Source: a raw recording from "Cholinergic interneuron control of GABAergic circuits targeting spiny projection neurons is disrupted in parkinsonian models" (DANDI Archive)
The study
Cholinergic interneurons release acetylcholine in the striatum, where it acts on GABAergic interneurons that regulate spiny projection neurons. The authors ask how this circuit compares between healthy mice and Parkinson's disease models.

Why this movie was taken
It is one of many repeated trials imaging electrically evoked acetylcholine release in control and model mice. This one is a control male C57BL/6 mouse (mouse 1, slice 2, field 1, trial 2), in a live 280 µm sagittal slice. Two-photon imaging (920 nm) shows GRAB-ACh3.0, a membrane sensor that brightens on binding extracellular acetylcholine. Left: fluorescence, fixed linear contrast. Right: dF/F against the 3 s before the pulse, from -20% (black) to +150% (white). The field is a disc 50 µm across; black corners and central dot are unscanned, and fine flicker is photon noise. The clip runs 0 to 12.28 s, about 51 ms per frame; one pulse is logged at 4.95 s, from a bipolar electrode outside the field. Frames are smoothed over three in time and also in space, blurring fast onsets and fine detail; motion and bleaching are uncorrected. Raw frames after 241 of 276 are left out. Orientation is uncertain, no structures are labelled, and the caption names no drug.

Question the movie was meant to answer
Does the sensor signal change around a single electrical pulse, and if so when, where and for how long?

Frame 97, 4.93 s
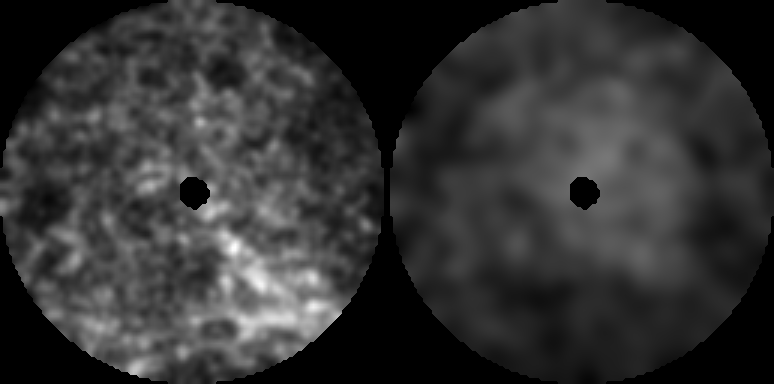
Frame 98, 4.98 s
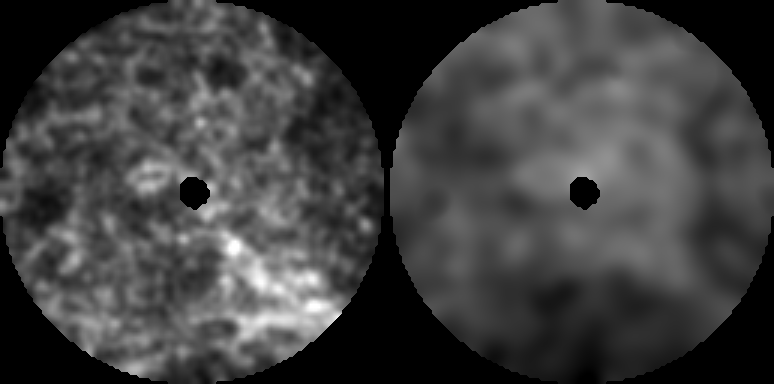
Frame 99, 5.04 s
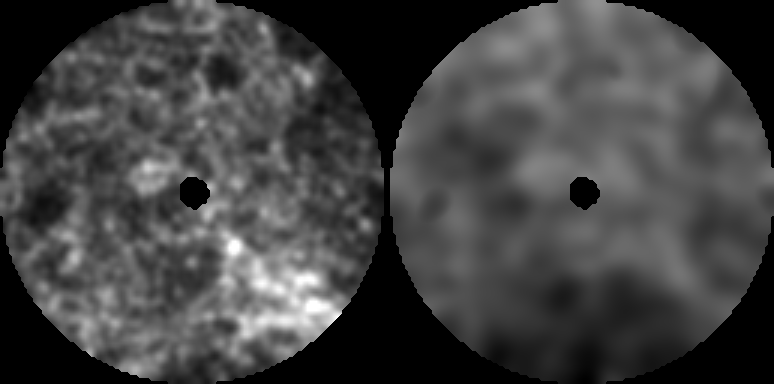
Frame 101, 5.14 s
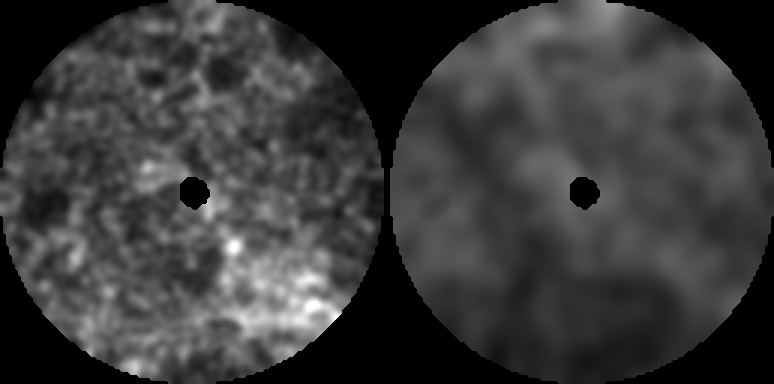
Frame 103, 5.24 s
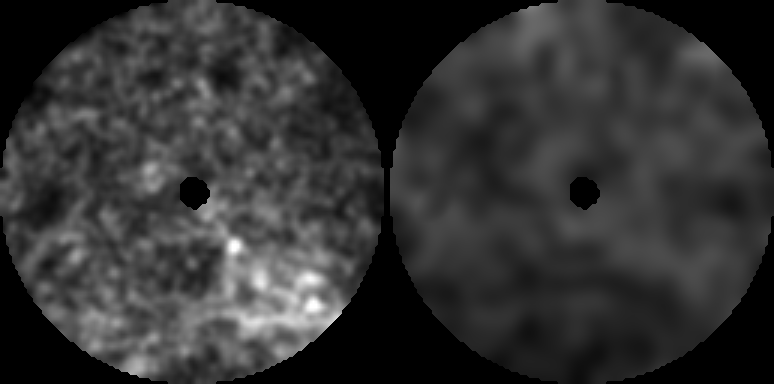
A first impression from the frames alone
A sharply bounded sector barely responds although it holds plenty of sensor. Seen: while most neuropil brightens by roughly a quarter to a half, this sector stays within a few percent of baseline and reaches only about 5-6%. Its border is curved and abrupt over a few micrometres at 5.04-5.14 s, and its resting fluorescence is at least average. Scan order cannot explain it once whole post-pulse frames are averaged. Inference: the sector is about the size of a cell body or small axon fascicle, so it could be a sensor-expressing soma with much intracellular sensor, a fibre bundle lacking cholinergic varicosities, a local gap in cholinergic innervation, or membrane already saturated by tonic acetylcholine. Each would change how a whole-field average should be read.

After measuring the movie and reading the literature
A bright striatal patch that barely reports acetylcholine
In one trial in one mouse brain slice, a pulse lit up an acetylcholine sensor across most of the view, but a patch at the border, brighter than average at rest, hardly responded; what the patch is was not tested, and a nerve-fibre bundle, cells holding sensor that acetylcholine cannot reach, or a gap in release all remain possible.

A single pulse releases acetylcholine through most of this 50 µm striatal field, but one sector at its lower edge hardly registers it. The first reader's observation holds, in one trial of one field. None of the other 5 movies shows a sector this large, and no repeat trial of the field was available, so I cannot say the border is fixed.

The sector covers about 220-300 µm2 and is cut off by the field border. It peaks at 6.0% while the rest reaches 40.7%. This is not just division by a bright baseline: sector fluorescence is about 1.6-1.7 times the median, yet its absolute change is several-fold smaller. At the same resting brightness, dF/F is 3.6% inside and 29.8% outside. A sector drawn from early frames gives 0.07 of the field response in held-out later frames, and the reverse gives 0.20. In-plane motion, saturation, gross focus change and scan position do not explain it. Single-plane smoothing could blur the edge but not abolish a response.

Several results limit the reading. Much of the residual signal sits within 3 µm of the edge; beyond 5 µm it is 2.0%, not distinguishable from zero, and blur may contribute. It peaks about two frames later than the field after detrending, a lag whose error I did not compute. The edge fits at 2.5-3.9 µm, but its bootstrap range runs from about 1 to 9 µm or more. I therefore withdraw a tighter width from a check.

The cause is untested. A fibre fascicle is my first choice, narrowly: hSyn drives the sensor, and the curved edge fits a radius of about 17 µm. But the texture test did not show fibres, and the brightness is unexpected. Sensor that cannot respond is close behind; a smaller very bright weak spot in 846 survives held-out testing, showing that bright weak spots occur elsewhere, whatever their cause. A release gap is also open: a toy diffusion model predicts a broader edge of about 7 µm, but that lies within the uncertainty, and a length constant near 1 µm is quoted for another brain area.

The source paper averages fluorescence per ROI over three trials, and the text I read reports no spatial map. Locally differing striatal acetylcholine signals are known at coarser scale (PMC12711930), so this is one case of a known kind. In this field, leaving out the sector raises the peak response from 33.4% to 40.6%, so field composition can shift a measured amplitude. Agonist and antagonist application, repeat trials and a myelin and ChAT stain would decide the cause.

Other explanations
(a) Sensor that cannot respond (intracellular, immature, or other fluorescence) in one or more cells; about 30%. For: only about 90 of 826 units need be responsive sensor; a small very bright weak spot exists in 846. Against: 27 µm chord, cut off, exceeds a spiny-neuron soma (background); no cell outline in resting F. Similar bleaching weakly disfavours a different fluorophore. 
(b) Gap in release within ordinary neuropil (no innervation, or axons not recruited); about 23%. For: the residual signal lies mainly near the edge and peaks slightly later, as inward diffusion would give (lag not tested for significance); a published length constant near 1 µm (quoted in PMC8878708) permits a sharp edge. Against: my toy model with D* 0.15 and 27 ms hydrolysis gives about 7 µm where fits give 2.5-3.9 µm, but the bootstrap reaches 9 µm, so this is weak. 
(c) Tonic saturation; about 4%; needs a steep standing gradient; not tested. 
(d) Artefact; about 4%. 
(e) Vessel or other structure; about 4%.

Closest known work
Nearest opened: PMC12711930 (keyword passages): two-photon ACh sensor imaging in dorsal striatum in vivo shows heterogeneous signals across about 50 x 50 µm tiles. Same: ACh signal differs locally and not by resting F. Differs: behaving mice, iAChSnFR, behavioural tuning, tile as large as this whole field. Left as new: one bright, weakly responding sector within a single such area, after an electrical pulse in a slice. 
PMC8878708 (opened in part): review and model of short-range striatal ACh, quoting a length constant of about 1 µm from Zhu 2020 (entorhinal cortex; original not opened). Same: micrometre-scale gradients are plausible. Differs: about release sites, not tissue sectors. 
PMC10611775 (search abstract only): striatal ACh waves; differs in scale and kind. 
PMC5509666 (search abstract only): less dopamine release in some striosomes; different transmitter and scale. 
No paper describing a sensor-bright, ACh-unresponsive striatal sector turned up in these searches.

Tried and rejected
Constant background or ratio artefact as sole cause: rejected, absolute dF is 4-8 times lower; replacement of most sensor by insensitive fluorescence is not rejected. In-plane motion, saturation, gross focus jump: not seen. Scan timing: affects the first pulse frame, not the later frames that keep the sector. Apparent negative dF/F: within noise. My earlier sharp-edge figure of 2-2.5 µm and the deep-sector z of 3.7: withdrawn, distance map contaminated at the rim; redone in a check. My earlier statement of no delay: narrowed, a small unassessed lag exists. Fibre texture: inconclusive. 
Could processing produce it? It is a single plane with no projection. Smoothing (three frames, 1.2 raw px) blurs the edge and can leak signal inward, but cannot remove a response. dF/F was recomputed from the 8-bit left panel with an estimated offset; a uniform offset error cannot remove the absolute difference. The excerpt is one of several trials, so a trial-specific event remains possible.

